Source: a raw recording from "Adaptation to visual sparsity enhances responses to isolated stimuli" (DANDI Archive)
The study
The authors image genetically targeted motion-vision neurons in the optic lobe of living, head-fixed Drosophila viewing light and dark patterns, and ask whether these neurons adapt to stimulus sparsity, that is, whether contrast changes are rare and isolated or dense.

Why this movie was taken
It is one of many recordings across cell types, not chosen for what it shows, and may be uneventful. A SPARC-labelled subset of direction-selective T4/T5 neurons expresses GCaMP6f (brighter = more calcium; metadata genotype nSyb-PhiC31_+;R59E08_SPARC-I-GC6f;R42F06_+) in a 2-7-day-old female. One two-photon plane. Top: background-subtracted fluorescence. Bottom: difference from each pixel's clip median (grey none, white brighter, black dimmer). First minute of a 17 min recording: 195 frames, each averaging 4 raw frames, about 0.31 s apart at the stated 13 frames/s (the file also carries a conflicting rate of 3). Both panels are smoothed, with fixed contrast. Stimulus identity and timing are not recorded; scale and orientation are unknown. Speckle is photon noise; paired black and white edges may be tissue motion, faint stripes stray stimulus light. No motion or bleaching was corrected for this clip beyond the authors' own motion correction.

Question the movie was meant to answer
Does calcium in the labelled T4/T5 neurons change during the visual stimulation session, and if so where and when?

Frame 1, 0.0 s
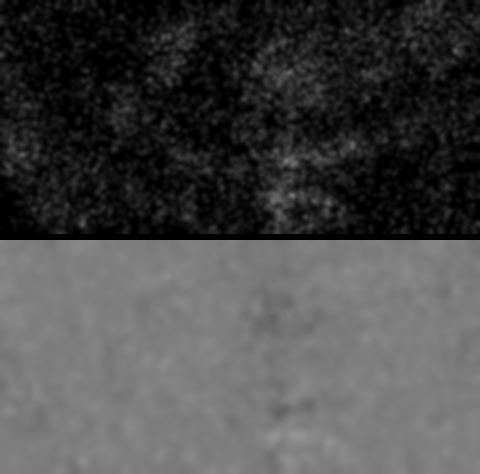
T4 and T5 are the fly's first direction-selective neurons. From other work, T4 dendrites in medulla layer 10 detect moving brightness increases, while T5 dendrites in the lobula detect moving decreases. Each compares inputs from neighbouring columns with different delays, and its axon carries the result to one of four lobula plate layers, one per direction. Depolarization opens voltage-gated calcium channels, and GCaMP6f reports the calcium that enters. SPARC recombination leaves only a random subset of cells labelled, so individual arbors can stand apart in a dense neuropil. The experiment asks whether these cells change their sensitivity when contrast changes are rare rather than dense.

The labelled neurons now appear close to resting calcium. Their processes form dim, broken patches, the clearest being a diffuse central patch and a brighter cluster beneath it, probably neurites or terminals; T4 cannot be told from T5 here. Compared with the clip median, the central patch is slightly dim, as is a small spot just above the lower cluster, while the cluster itself is slightly bright. The central patch may therefore be more active later, but the adjacent dark and bright areas below could equally come from a small tissue shift. One frame cannot show a visual response.

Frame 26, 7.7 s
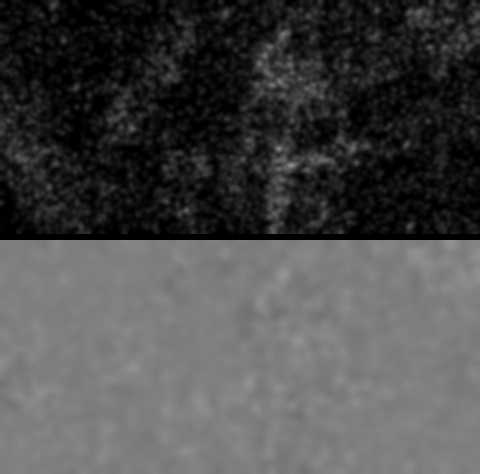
The labelled T4/T5 neurons show no sustained calcium rise over these eight seconds. A strong visual response should brighten particular terminals or dendrites well above their surroundings, yet the difference signal stays close to the median, with only weak, scattered flecks. The cells may be receiving no motion in their preferred direction, or their responses may be too small for this photon count.

The lower cluster now resolves into a stalk with a side branch, leading up toward the central patch, as expected of a neurite joining an arbor, though this plane cannot prove they are one cell. The stalk became clearer within about a second, while the extra lower branch seen at the start faded. Such a change in outline suggests that tissue moved slightly through the focal plane rather than calcium entering. The central patch's initial dimness therefore probably reflects that offset, weakening the earlier suggestion of later activity. One spot on the stalk brightened near 3.7 s but did not last, so it is not a secure transient.

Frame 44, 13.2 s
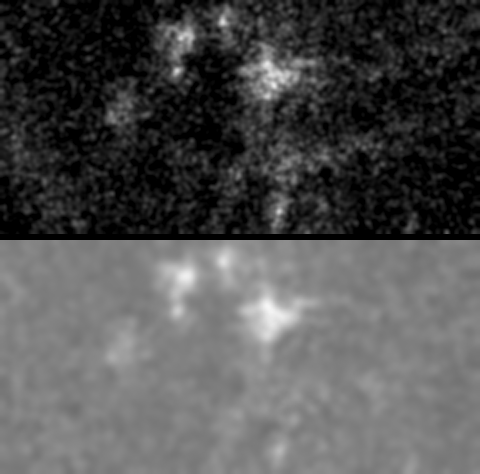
The labelled T4/T5 neurons now produce calcium transients at separate sites and different times. Photon noise in unlabelled tissue has climbed since about 8 s, before any clear response, probably because more stray stimulus light reaches the detector, so a visual trigger is likely. Part of the central patch brightens near 10.5 s and is back near baseline by 11.4 s, when a horseshoe-shaped arbor lights up on the side of the stalk opposite its side branch. It peaks at 11.7 s, as one upper cluster begins to rise, and has lost more than half its signal by 12.0 s, when a spot low on the stalk flares. The other upper cluster follows by 12.3 s and an arbor below the clusters rises weakly by 12.9 s. The clusters are now brighter, the stalk spot is fading, and much of the central patch is strongly active. The signals lack matching dark edges, so a tissue shift is unlikely.

T4/T5 cells view small patches of space, so local stimuli or motion in different preferred directions probably recruit different arbors. The order does not form a simple sweep, and without stimulus timing the cause stays open. The central patch does become active later, contrary to my earlier doubt. Its peak does not coincide with the stalk's, which weakens the idea that they are one cell, though compartments of one neuron can differ.

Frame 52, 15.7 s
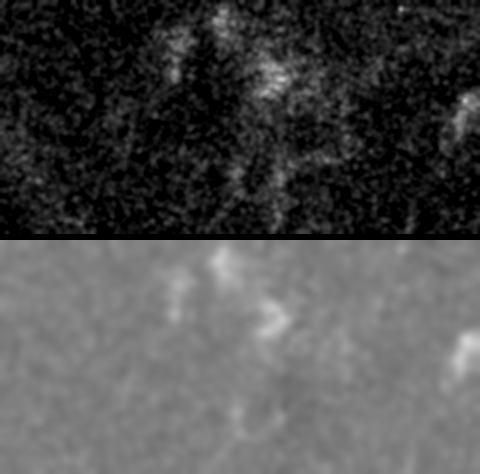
The central arbor stays active for about two seconds, brightening further to a peak near 14.8 s, then drops sharply by 15.7 s. GCaMP6f usually decays within about a second, so calcium was probably still entering through continued or repeated depolarization. At the peak, a thin process running down from the arbor, beside the stalk, brightens with it, while the stalk and its side branch barely change. This process is probably the arbor's own neurite, which further weakens my early idea that the stalk feeds it.

Activity also shifts between sites. One upper cluster stays bright until 14.8 s and then fades; its neighbour dims by 13.5 s and rises again at 15.4 s. An arbor at the far edge, beyond the central arbor, climbs from 14.2 s and is now among the most active. Separate drive to different cells fits best, perhaps as the stimulus changes place or direction. A slight focus shift may exaggerate the last drop, but cannot easily explain these opposite changes.

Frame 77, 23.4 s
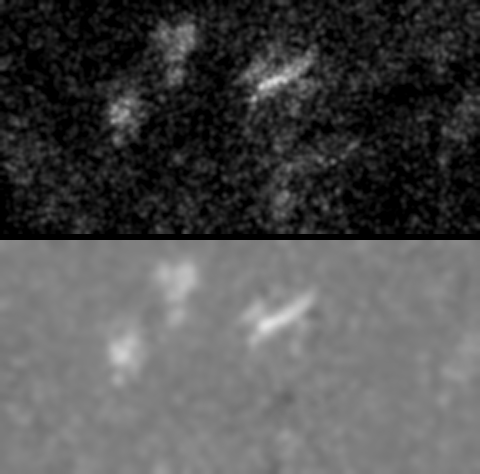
The labelled T4/T5 neurons stay active in shifting groups, pause, then respond again with a different combination. One upper cluster peaks at 17.2 s and again at 19.7 to 20.0 s. The arbor below the upper clusters, only weakly raised near 13 s, now gives separate pulses at 16.9, 18.5 and 20.0 s. The central arbor joins its 18.5 s pulse, so the two are not simply taking turns. By 20.9 s most of these sites are near baseline while the far-edge arbor stays bright, so the lull is neither a global silence nor simple loss of focus. That arbor remains raised through 22.8 s, far longer than one GCaMP6f decay, suggesting sustained or repeated drive.

At 23.4 s it has fallen close to baseline, while the lower arbor, the other upper cluster and a thin oblique process through the central arbor are bright. Their joint rise within about a second suggests a shared stimulus change, perhaps of direction or place. The oblique process differs from the earlier active area, so the central patch probably holds more than one neurite. The stalk's side branch also looks sharper, so a small focus shift may contribute to that thin outline.

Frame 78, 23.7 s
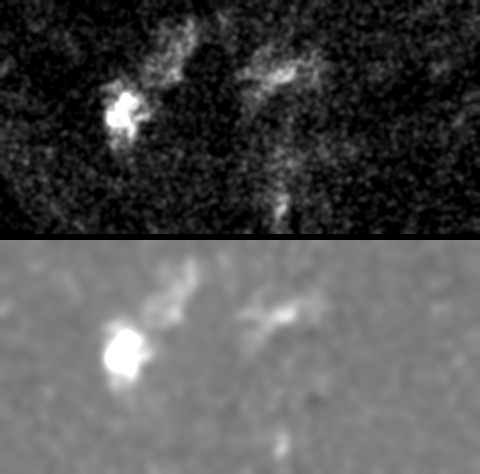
The arbor below the upper clusters undergoes a large, fast calcium rise, more than tripling within one 0.31 s step to the strongest signal so far. GCaMP6f can rise this quickly when depolarization opens many calcium channels at once, so the cell is probably receiving strong drive, perhaps motion near its preferred direction in its small patch of view. The signal fills a compact body with short, finger-like lobes, as a T4/T5 terminal or dendritic tuft might look. The central arbor does not share this surge, so the drive looks local. The upper cluster does extend into tissue on the side facing the surging arbor, so a neighbouring cell is probably joining more weakly.

The tissue may also have moved slightly in depth: the oblique process loses its thin outline, the stalk's side branch disappears, and the far-edge arbor briefly drops out. This may add to the flare, but there is no matching dark edge beside it. It also weakens my use of the oblique process as evidence for a second central neurite. The low stalk spot brightens too, either sharpened by this shift or starting a response of its own.

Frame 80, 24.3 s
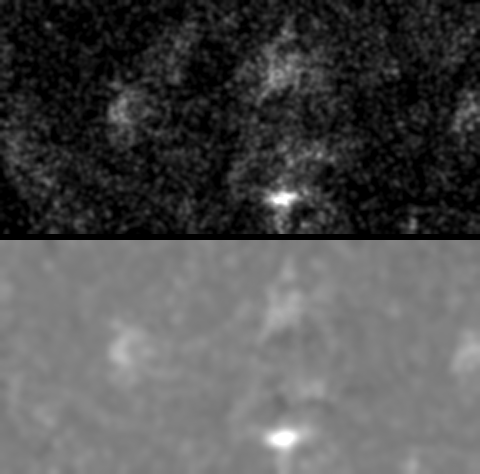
The strong calcium rise below the upper clusters was a brief pulse: the arbor falls well below its peak by 24.0 s and is only a faint, partly hollow patch by 24.3 s. Calcium is probably being cleared by pumps and buffers after the drive ended. Because the arbor keeps its lobed shape at 24.0 s, the first drop looks mostly like calcium decay. The upper cluster and oblique process fade too, while the far-edge arbor rises again from 24.0 s, so activity still shifts between sites.

At 24.3 s a compact site low on the stalk suddenly becomes the brightest. It lies within a few percent of the field's width of the spot that flared at 12.0 s and reaches about the same strength, so the same neurite has probably had a second calcium transient. It looks broader this time, and the central arbor changes shape at the same moment, so some tissue movement is likely. A dark gap just beyond it appears to be unlabelled space rather than tissue that has moved away.

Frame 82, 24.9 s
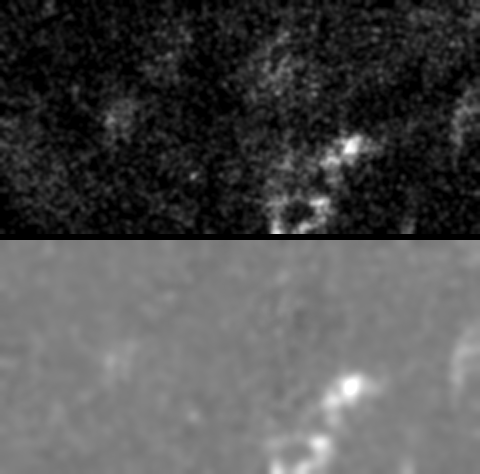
The labelled T4/T5 neurites around the stalk light up one after another, while most other arbors quiet down. At 24.6 s the low stalk site dims, and a small loop at the stalk's foot, on the side branch's side, surges around a dark gap. By 24.9 s the loop has dropped to about half, and a beaded process further out, already faintly raised at 24.6 s, becomes the brightest site. The central arbor and the arbor below the upper clusters fade toward baseline.

Each site brightens and dims in place around the same dark gap, so sideways drift is unlikely. The lobula and lobula plate are laid out by visual position in other work (PMC5582866), so a moving edge could recruit neighbours in turn, though one short sequence cannot show this. The loop loses half its signal in 0.3 s and three-quarters in 0.6 s, as the arbor below the clusters did just before, so ordinary GCaMP6f decay explains it. The 24.3 s flare now looks like a real transient where the loop meets the stalk. The loop is not the horseshoe of 11.4 s, which lies on the stalk's other side and stays quiet.

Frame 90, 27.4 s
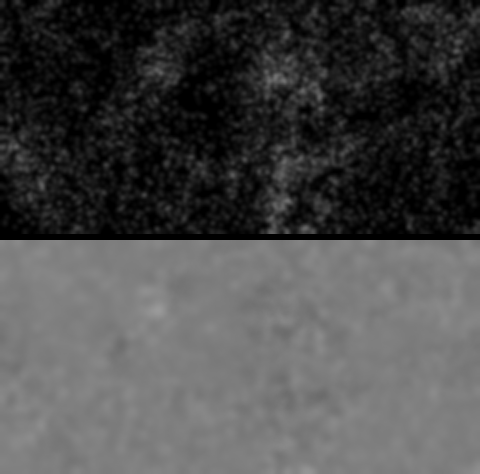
The labelled T4/T5 neurons fall quiet together, the first pause since activity began in which no arbor stays clearly raised. The beaded process loses much of its signal by 25.2 s, and it, the loop at the stalk's foot and the far-edge arbor are near baseline by 25.8 s. That pace fits GCaMP6f releasing calcium as pumps and buffers clear it, with little new entry. The stalk and its side branch remain faintly visible, so loss of focus alone does not explain the silence. Photon noise in unlabelled tissue also falls back to its opening level by about 27 s, so less stimulus light is probably reaching the preparation and the pause probably reflects a dark or quiet part of the stimulus.

As the flare fades, the side branch's outer end appears where the bead was brightest, so what I called a separate beaded process is probably part of that branch.

One upper cluster brightens slightly at 27.1 to 27.4 s, but the arbor below it dims nearby, so a small tissue shift could explain this as well as a new response.

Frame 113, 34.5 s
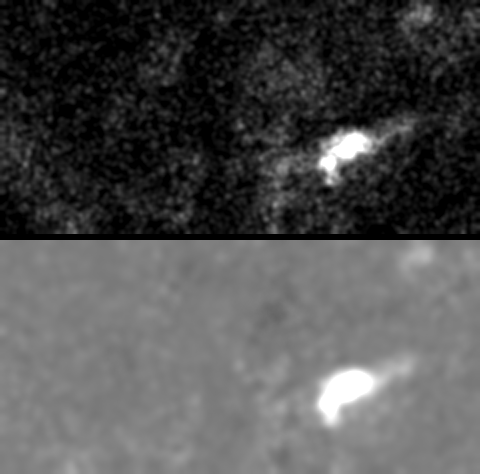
The labelled T4/T5 neurons stay near resting calcium for about six seconds, then one arbor at the outer end of the stalk's side branch responds very strongly. The long pause, with the stalk still in view, probably reflects no effective motion in these cells' patches of view. Photon noise starts to rise again near 31.5 s, so stimulus light is probably returning before the response. The outer branch is faintly raised at 33.2 to 33.8 s, clearly bright at 34.2 s, and by 34.5 s a lobed body there is the brightest signal so far. Strong depolarization opening calcium channels, perhaps from motion in the preferred direction, would explain it. No dark edge accompanies the flare, and the stalk stays in place, so sideways shift cannot account for it.

A thin process running outward from the body, away from the stalk, brightens with it, while the stalk hardly changes. This is probably the arbor's own neurite, so my assignment of the bead to the stalk's branch now looks doubtful, although calcium may be confined within one cell. A separate patch further out rises at 34.2 s and is already fading, but the far-edge arbor and the central arbor do not join, so the drive remains selective.

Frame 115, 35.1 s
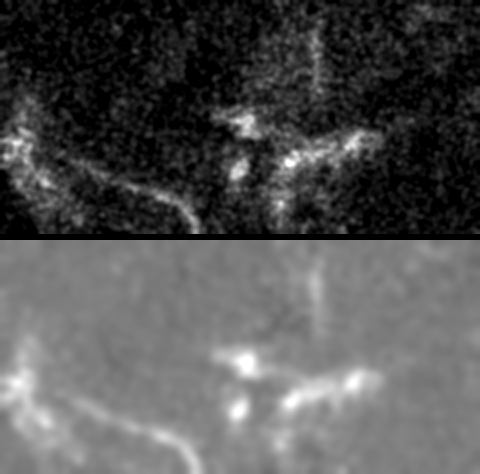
The calcium signal moves inward along the stalk's side branch, then other T4/T5 neurites light up as it fades. At 34.8 s the lobed body has become a bright bar reaching the top of the stalk, and its outer neurite has dimmed. By 35.1 s the bar is weaker, while two compact sites across the stalk, between it and the horseshoe, brighten with a distant arbor and a long curved neurite. The stimulus may now be driving other cells. The outer branch led and the low stalk follows, the reverse of 24.3 to 24.9 s, though the loop at the stalk's foot takes no part this time.

The lower of the two sites lies on the course of the thin process that brightened with the central arbor at 14.8 s. The central arbor stays quiet now, so a different cell may overlap that process.

The brain may also have shifted in depth. The curved neurite appears sharply along its whole visible length within 0.31 s, and a thin process appears at the central arbor from 34.8 s, so focus could explain part of both. The filled branch revives the idea that the flaring body belongs to it.

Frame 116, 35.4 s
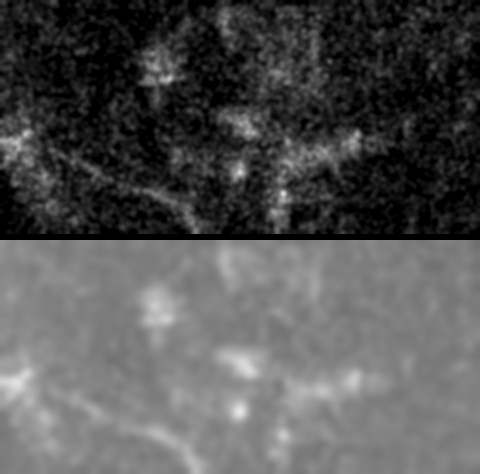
The T4/T5 response now moves on to another arbor while the sites active at 35.1 s fade. A compact, lobed arbor in the upper group rises from near baseline within 0.31 s, with a fainter rise in an upper cluster beside it and a weak one in the horseshoe. Local depolarization and calcium entry, perhaps as the stimulus reaches another patch of view, would explain this. Meanwhile both sites between the stalk and the horseshoe, the side branch and the distant arbor dim but stay above their medians. Such partial loss fits GCaMP6f decaying after drive weakens.

The curved neurite keeps its course and dims along with the distant arbor it runs toward. It is therefore more than a one-frame focus artefact, and it is probably that arbor's neurite, though their join is unclear.

Depth movement may still matter: the thin process at the central arbor blurs and the side branch loses its sharp edges, while the low stalk spot stays bright. Some of the dimming, and part of the new arbor's rise, may be focus rather than calcium.

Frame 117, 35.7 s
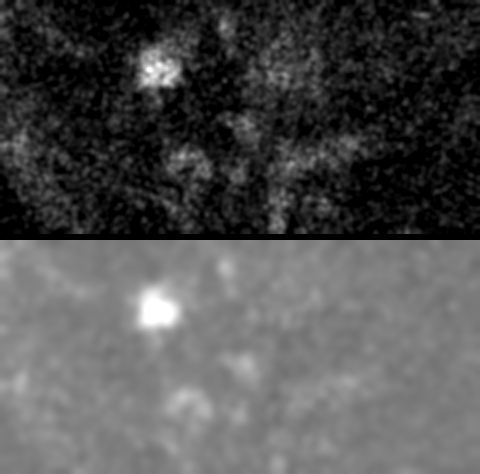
The upper-group arbor that began to rise at 35.4 s now undergoes a large calcium surge, becoming by far the most active site. Calcium was probably still entering through channels opened by strong, local depolarization, perhaps as motion in its preferred direction crossed its patch of view. The arbor keeps its place and compact outline while its whole body fills in, and the neighbouring arbors brighten far less. That makes a real response much more likely than the focus change I allowed for at 35.4 s.

The horseshoe, which responded at 11.4 s and began to rise at 35.4 s, is now clearly raised, though to less than half its earlier peak. The same cell has therefore probably been driven a second time.

The two sites nearer the stalk, the side branch and the distant arbor continue to fall, as expected when calcium entry weakens. The curved neurite, nearly lost, has kept about a third of its 35.1 s signal after 0.6 s. That is close to the decay of the sites beside it, so calcium clearance explains it, although the stalk blurs slightly and a small depth shift may add to the loss.

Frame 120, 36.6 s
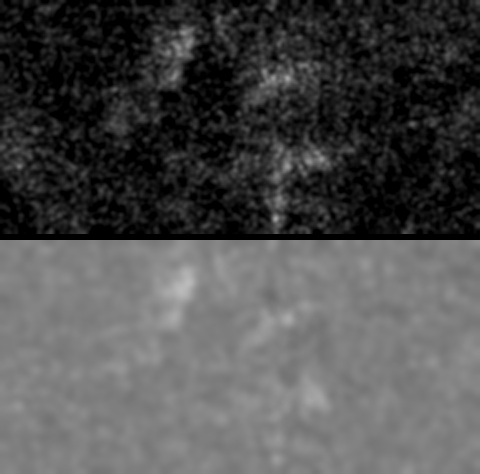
The upper-group arbor's calcium surge is already ending, and activity passes to the cluster directly beside it. By 36.0 s its body has lost over a third of its peak signal, while an adjoining lobe lights up. The body then fades further, and at 36.6 s the lobe is the brighter remnant. The lobe lies where the upper cluster responded from 12.3 s and again at 23.4 s, so it is probably that cell, driven slightly later than its neighbour, perhaps by the same moving edge. The second upper cluster strengthens modestly at 36.3 s, then dims too. Elsewhere the horseshoe and the sites beside the stalk approach baseline by 36.3 s, as expected once calcium entry stops and pumps clear it.

The oblique process through the central arbor returns with small dim areas beside it, and the stalk narrows. This looks mainly like tissue movement, which could also contribute to the change in the upper arbor's outline. The small rise on the side branch near the stalk is equally uncertain.

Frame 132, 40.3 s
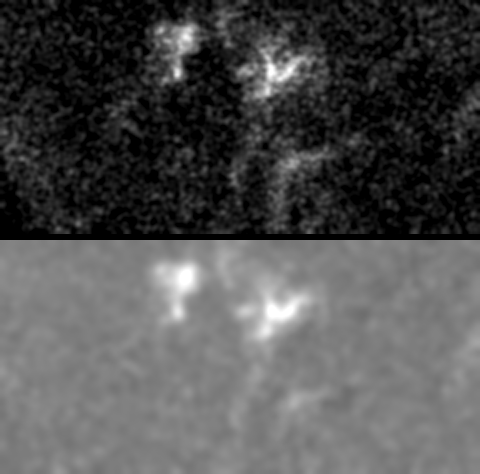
The central arbor and the upper cluster still raised at 36.6 s now respond together in two main calcium pulses, as they did around 13 to 15 s. The cluster is still at almost half its 36.0 s level at 37.2 s, when the central arbor is near baseline. The central arbor rises at 37.5 s, both are strong at 38.5 to 38.8 s, both fall to about a third by 39.7 s, and both surge again by 40.3 s. The two cells probably share a preferred direction or see the same large stimulus, and the fall between pulses suggests drive weakened long enough for much of the calcium to be cleared. The arbor below the upper clusters joins only the first pulse, so the drive is still selective.

The thin process beside the stalk brightens with the central arbor in both pulses, supporting the earlier idea that it is that arbor's neurite, while the stalk stays near its usual level.

The central arbor's branches are crisper at 40.3 s, and a dim area borders the side branch, so a slight focus shift may sharpen the second pulse. It is unlikely to create both pulses, because the stalk remains visible throughout.

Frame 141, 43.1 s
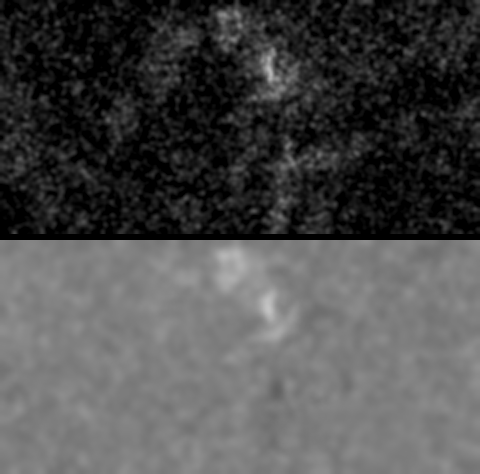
The central arbor and its upper partner pulse together again, while the second upper cluster stays active on its own schedule. After 40.3 s the pair dips for one frame, recovers at 40.9 s, falls low by 41.5 s and peaks together at 42.2 s. The central arbor then matches its 40.3 s level and the partner reaches about two-thirds of its own; both have mostly faded by 43.1 s. The peaks since 38.8 s are about 0.6 to 1.5 s apart, so the drive is repeated but not clearly periodic. The shared timing again suggests common visual or movement-related input.

The thin process beside the stalk follows the same course: it is almost lost at 41.2 s, visible along most of its length at 42.2 s and nearly gone by 43.1 s. This supports its being the central arbor's neurite, though another cell may overlap it.

The second upper cluster, between the two arbors, peaks at 41.2 and 42.5 s, as the pair dims, and remains raised at 43.1 s. It was active in the same place before 20 s, so real calcium is likelier than a depth shift. The arbor that surged at 35.7 s also peaks at 42.5 s, which makes the upper group look broad and hollow.

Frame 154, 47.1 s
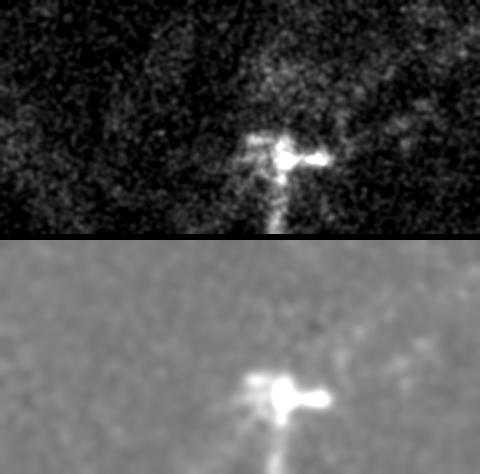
The labelled T4/T5 neurons finish one round of activity, then respond in a sequence that runs inward to the stalk. The central arbor gives a weaker pulse at 44.0 s, with its upper partner and, faintly, the arbor below the clusters, and is near baseline by 44.9 s. No clear pulse follows, so the series has stopped. The second upper cluster stays raised until 45.8 s, as expected of continuing calcium entry.

The far-edge arbor, now arch-shaped, rises from 45.5 s and peaks at 45.8 s. Two other outer arbors, one of them just beyond the side branch's outer end, follow at 46.2 s and have mostly faded by 47.1 s, when the stalk top, side branch and fine processes beside it flare extremely strongly. Because the stalk stays in place, sideways drift cannot explain this order; a moving edge crossing neighbouring patches of view probably can.

The stalk shaft brightens too, with calcium appearing continuous into the side branch. This supports their being one neuron, against my doubt at 34.5 s, although overlap in depth remains possible.

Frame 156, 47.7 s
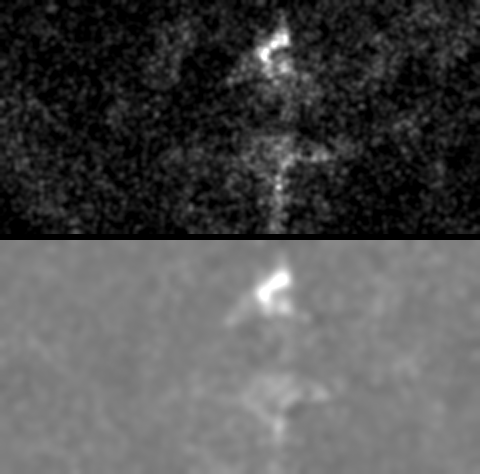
The stalk's strong calcium response is already ending, and activity passes across a quiet gap to the upper part of the central arbor. By 47.4 s the stalk top, side branch and fine processes have lost about half their signal and by 47.7 s most of it, while a hooked band and a smaller lobe in the central arbor rise from near baseline. The band is still very bright at 47.7 s, so calcium probably kept entering there, perhaps because a moving stimulus had reached that cell's patch of view.

The branch and stalk top fade together and remain joined, which again fits one neuron, though overlapping neurites could look the same. Their fall matches the pace seen at earlier brief pulses, so GCaMP6f decay after drive ends is enough to explain it.

Only part of the central arbor is strongly active, and its presumed neurite beside the stalk does not clearly brighten with it. The hooked band may therefore belong to a different cell from the one that pulsed earlier.

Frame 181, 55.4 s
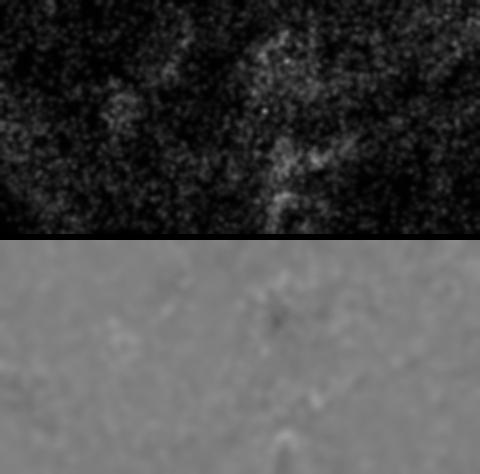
The labelled T4/T5 neurons run down from their last burst and settle into another shared lull. The stalk top rises again briefly at 48.3 to 48.6 s, far below its 47.1 s peak. By 48.9 s the hooked band has shrunk to a weak wedge, while the loop at the stalk's foot and the uppermost of the outer arbors active at 46.2 s are modestly raised. That outer arbor is the last to stand out, at 50.2 s, and from 51.7 s no arbor is clearly active. Calcium entry has probably stopped and pumps have restored resting levels. Photon noise returns to its low level by about 51 s, so the lull probably coincides with less stimulus light, as in the earlier pause.

The central patch now sits slightly below its median, as it did in the opening quiet period. Its median includes active moments, so this need not mean inhibition. It also suggests that its early dimness was partly true rest, not just the focus offset I favoured at 7.7 s.

At 55.4 s the stalk breaks into a hooked lower piece with a bright cap over a dim shaft, so tissue movement is likelier than a new response. The arbor below the upper clusters is only faintly raised.

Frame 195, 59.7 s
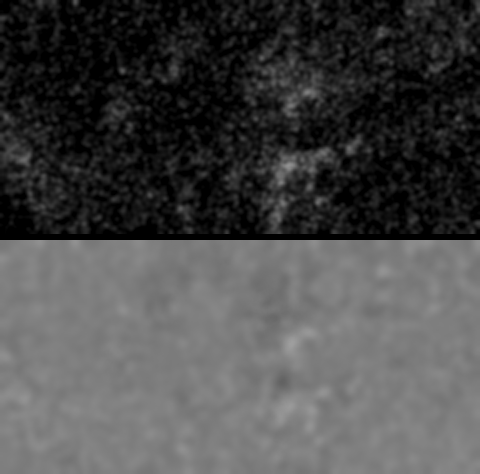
The labelled T4/T5 neurons stay close to resting calcium, extending the lull that began near 51.7 s to about eight seconds. Drive onto these cells probably remains weak; fading GCaMP6f cannot explain the quiet, because the stalk and side branch remain visible. Photon noise begins to rise again near 57 s, so stimulus light is probably returning as the clip ends.

Only small local changes break the quiet. The side branch's outer part is faintly raised at 57.2 to 57.5 s, with the patch further out, and is back near its median by 58.2 s. Its inner end and the stalk top brighten at 58.8 to 59.4 s and largely fade by 59.7 s, when a small hook appears at the central arbor's lower edge. The branch changes run inward as the much larger signal did at 34.5 to 34.8 s, and reach only about a fifth of it or less, so weak calcium entry is plausible. At 59.7 s a dim area lies between the hook and stalk top and the branch looks broken, so tissue movement may explain the hook. The stalk's hooked piece at 55.4 s had already become a more continuous shaft by 56.0 s, supporting movement there too.

